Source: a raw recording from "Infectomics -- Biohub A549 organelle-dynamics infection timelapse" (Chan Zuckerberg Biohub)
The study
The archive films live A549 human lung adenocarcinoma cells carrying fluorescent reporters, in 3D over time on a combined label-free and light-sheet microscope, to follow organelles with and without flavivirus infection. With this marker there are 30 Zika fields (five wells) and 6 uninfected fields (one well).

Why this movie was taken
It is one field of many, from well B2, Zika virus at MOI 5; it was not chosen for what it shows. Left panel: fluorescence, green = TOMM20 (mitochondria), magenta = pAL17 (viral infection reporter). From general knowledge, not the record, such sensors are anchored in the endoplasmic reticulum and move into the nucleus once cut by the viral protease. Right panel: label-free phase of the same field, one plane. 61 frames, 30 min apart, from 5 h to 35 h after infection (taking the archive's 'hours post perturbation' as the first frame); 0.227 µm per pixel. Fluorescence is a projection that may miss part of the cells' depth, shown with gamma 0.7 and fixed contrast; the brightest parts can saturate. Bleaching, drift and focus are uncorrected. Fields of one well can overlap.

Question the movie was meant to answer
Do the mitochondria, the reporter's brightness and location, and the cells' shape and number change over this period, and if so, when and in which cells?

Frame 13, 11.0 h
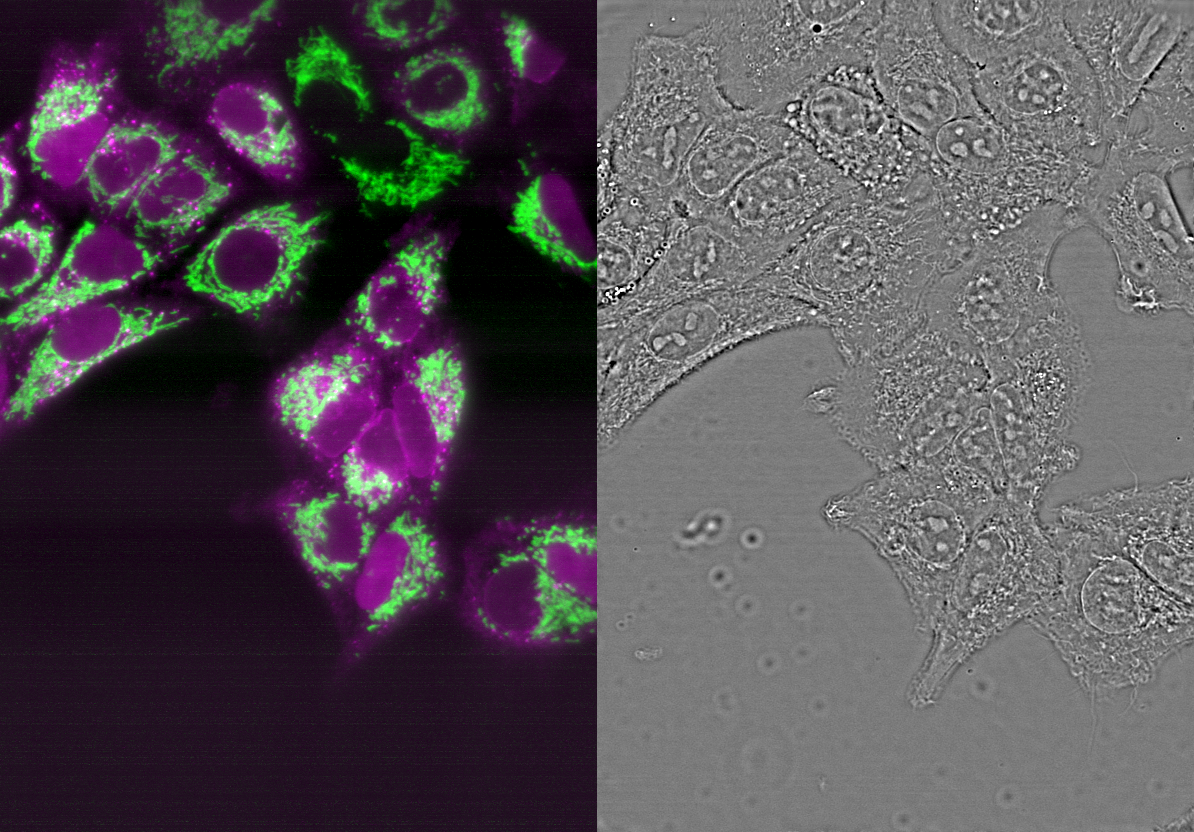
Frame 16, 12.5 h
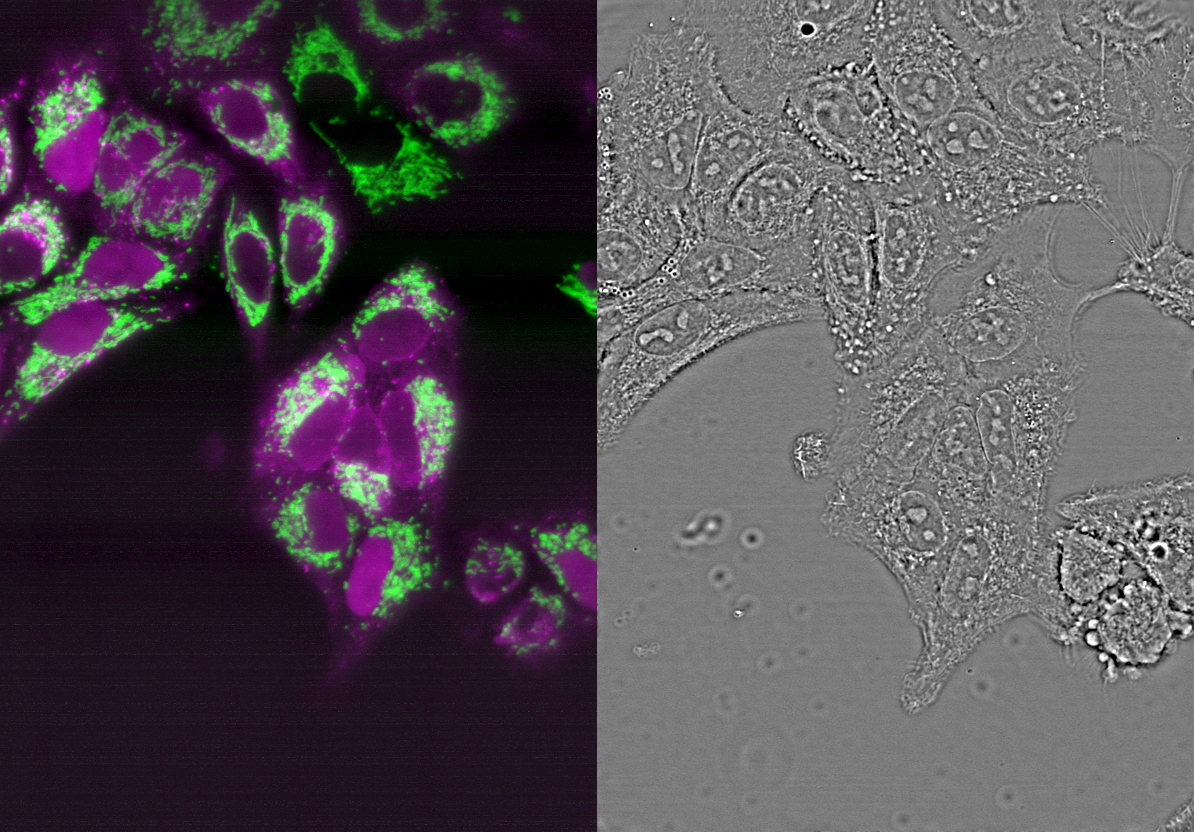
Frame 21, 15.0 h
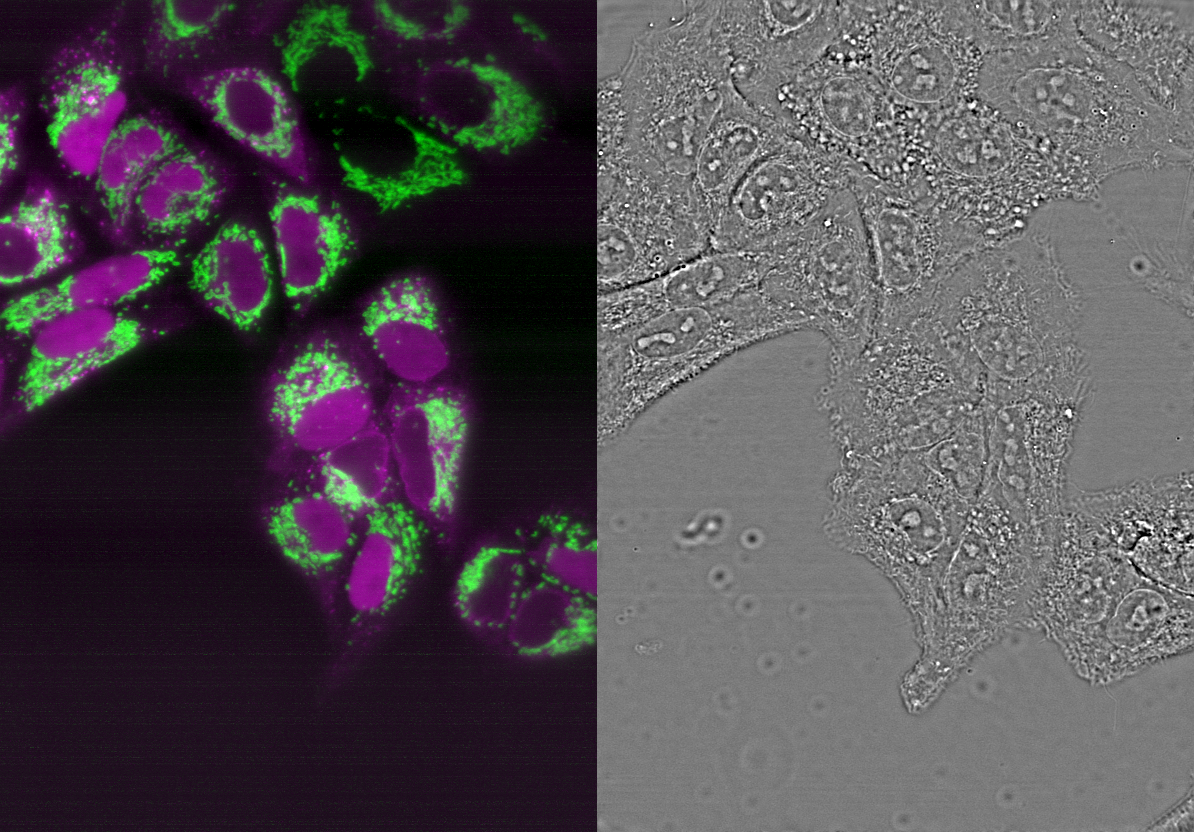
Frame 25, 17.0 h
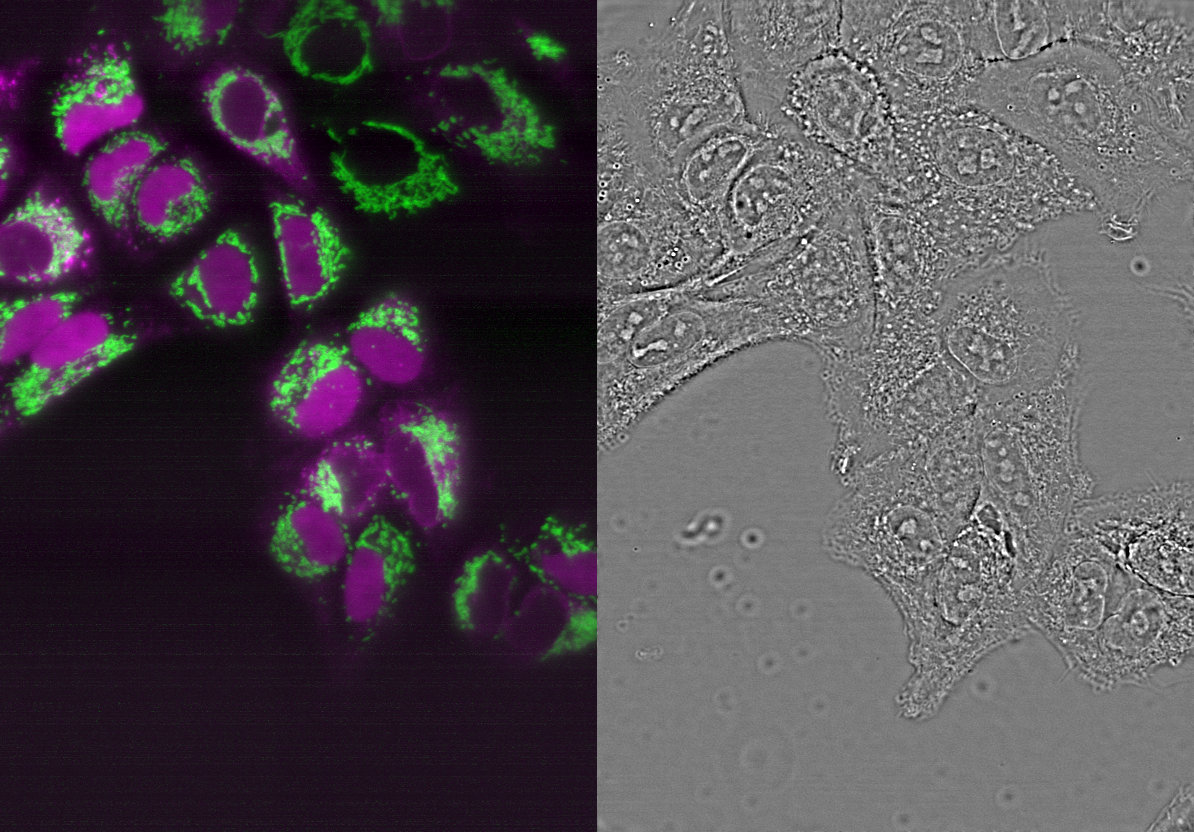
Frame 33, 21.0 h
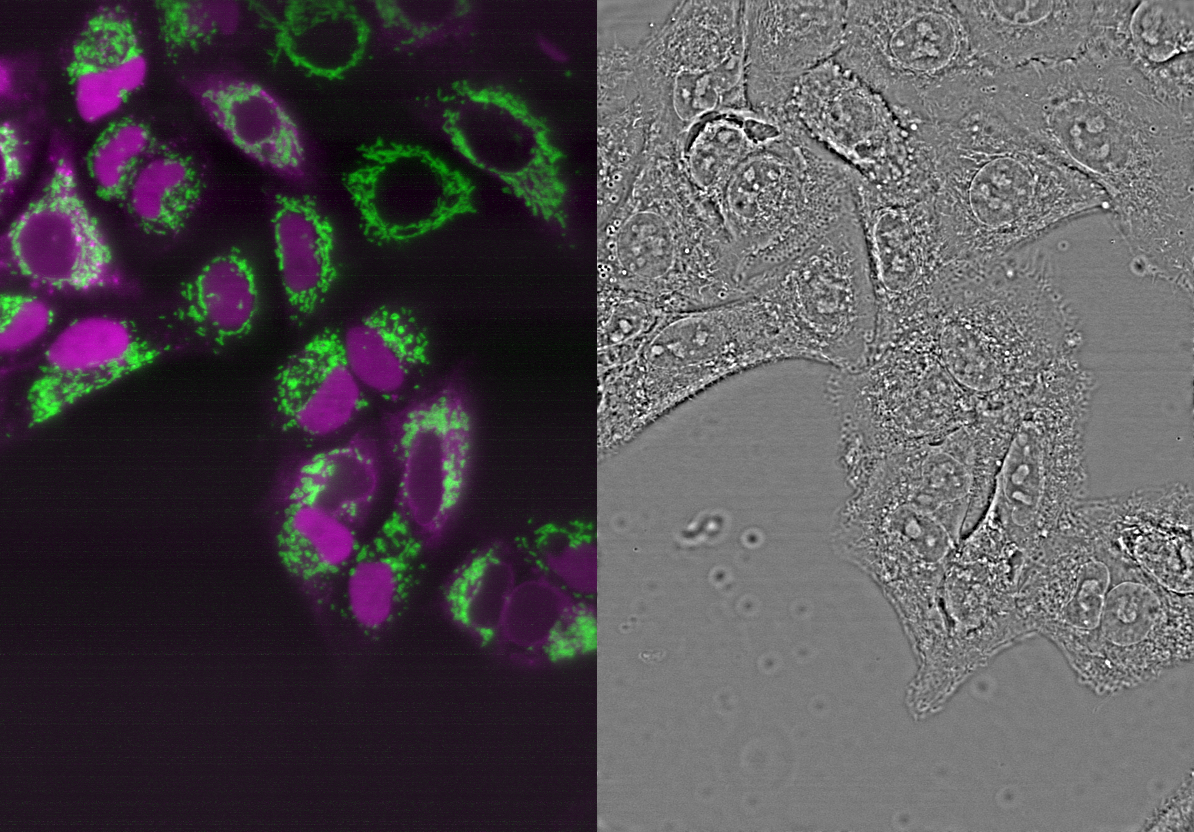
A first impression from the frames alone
Activated nucleus becomes kidney-shaped around a mitochondria-filled pocket, with a phase crescent over the same cell. From about 14 h the nucleus is notched, and by 17.5-19.5 h it is a bent crescent with mitochondria in the indentation. In phase, a sharp curved contour lies over this same cell, strongest near 18.5 h. The notes called it a fold. Rimmed and low-reporter cells keep rounder nuclei in the same frames. Flavivirus replication compartments are known to gather beside the nucleus and reorganise the cytoskeleton there, so the pocket could hold a viral factory pressing on the nucleus. A crowded neighbour or overlapping membrane remains possible.

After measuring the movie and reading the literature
Infected cell's nucleus bends around a mitochondria-lined pocket
In some cells whose Zika infection sensor has switched on, the nucleus bends like a bean around a pocket containing mitochondria, as already described for Zika's viral factories, while the dark curve seen in phase is a brief feature on the opposite side of the nucleus.

Does an infected cell's nucleus bend around a pocket of mitochondria, and does a phase crescent belong to it? What cannot be tested comes first: nothing labels virus, ER or cytoskeleton, no z-stack is available, and automatic nuclear outlines failed in the uninfected fields. Their raw solidity values did not show lower solidity in infected fields, and I do not rely on them either way.

The bend in the tracked cell is real. The pair are sisters from a division near 7.5 h, oval at 9-11 h. A notch is clear in the lower-right nucleus at 14 h, after reporter rose there. Solidity was 0.86-0.88 at 14-15.5 h, recovered to 0.93 near 17 h, fell to 0.86-0.87 at 18.5-20 h and reached 0.94 by 26 h. The sister was milder. Phase shows the same bent edge, so projection alone is an unlikely cause.

At 20 h I scored nuclei by eye, unblinded. Clear indentation was present in 11 of 42 activated nuclei in four infected wells, with 6 doubtful; in 0 of 40 non-activated neighbours, 1 doubtful; and in 0 of 29 uninfected nuclei, 4 doubtful. Without this movie it was 8 of 32. The difference survives counting doubtful nuclei (p 0.018), but sisters are not independent, activated nuclei are easier to see, and all controls come from one well. Most activated nuclei, 25 of 42, were not indented.

The pocket contains mitochondria. At 15-17 h they formed a rim around a poorer centre, with hand-picked, optimised centres, and by 18.5 h the centre had filled. A cleaner ring was followed in one B4 cell.

The crescent was linked to the pocket wrongly. It flares for about an hour, at 18-19 h, on the convex side, opposite the pocket and about 2 µm off the nucleus. A gap at the border of a contracting cell is my inference from one plane.

A Zika replication compartment beside the nucleus best explains the notch, by inference. One study reports that the nucleus is typically bean-shaped beside the toroidal viroplasm at 24 h (PMC8699624). Another shows one-sided replication vesicles in Zika-infected A549 cells and mitochondria condensing on them for West Nile virus (PMC13288479). An ordinary centrosome-side dent remains the main rival.

The record has no paper. The shape is already known. What remains is live timing in one cell and a mitochondrial rim in three selected cells, which would need viral RNA and ER imaged together.

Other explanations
1. Ordinary centrosome-side dent or post-mitotic shape without a viral factory, about 0.15. For: the pair are recent sisters; controls have one-sided mitochondria, flattened and 4/29 doubtful nuclei. Against: oval 1-3 h after division; clear cases 0/29 and 0/40 outside activated cells.
2. Detection bias, about 0.05 as full explanation: activated nuclei are brighter, so notches are easier to see. The score was unblinded and cannot exclude this for the frequency; it cannot create the notch in the tracked cell, which phase also shows.
3. Pre-death shrinkage, about 0.03. For: area falls, cell collapses by about 27 h. Against: notch starts 13 h earlier and eases at frames 41-43.
4. Crowding or overlap, about 0.02. For: other cells are near. Against: pocket faces away from the sister and contains the cell's own mitochondria.
Crescent: best read as a transient gap at the border of a contracting cell (about 0.8, inferred from one plane). A similar curve surrounds the nuclear side of one B4 cell at frames 34-40.

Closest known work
Nearest: PMC8699624 (opened in passages). Zika in SNB19 cells; mature viroplasm beside the nucleus in 79% at 24 h (60% toroidal), nucleus 'typically distorted into a concave bean-like shape adjacent to the viroplasm' (its Figure 1, Movie S1, not seen here). Same virus and shape. Differs: other cell line, ER and viral staining, no mitochondrial arrangement found in the passages searched. Left as possibly new: live order in A549 and the mitochondrial rim.
PMC13288479 (opened in passages): WNV and Zika, A549; one-sided vesicles, vimentin cage; mitochondria condensed with them (WNV). This reduces the novelty of the mitochondria. No nuclear shape in passages read.
PMC10754076 (opened in passages): live Zika main replication compartments, 50-300 µm², beside the nucleus; no nuclear distortion in passages read.
PMC13517270 (opened in passages): NS3 alone builds a similar structure.
PMC10766649 (opened in passages): SUN2 and cytoskeleton; no nuclear shape found.
PMC12968617, PMC8435300: search abstracts only, not opened.

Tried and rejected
Automatic outlines failed in controls: a check traced cytoplasm (low-solidity fractions were actually HIGHER in controls, 0.72-0.87 against 0.34-0.62; read as segmentation failure after viewing outlines). A check did not run. A check random walker returned discs, medians 0.97-0.98 everywhere, no information. A check leaked in many cells; raw medians 0.904 and 0.927 in controls against 0.967, 0.953, 0.914 and 0.878 in infected fields, so it does not support lower solidity in infected fields. No automatic test therefore separates infected from uninfected nuclei; only the by-eye count does. Crescent-pocket link rejected.
Projection: it could hide mitochondria above or below the pocket or make a core look empty, and one phase plane cannot place the crescent in depth. It is unlikely to make the notch, since phase shows the same edge. Fixed contrast and gamma favour seeing notches in bright nuclei. Five movies were opened, and close-ups were picked for the clearest examples.

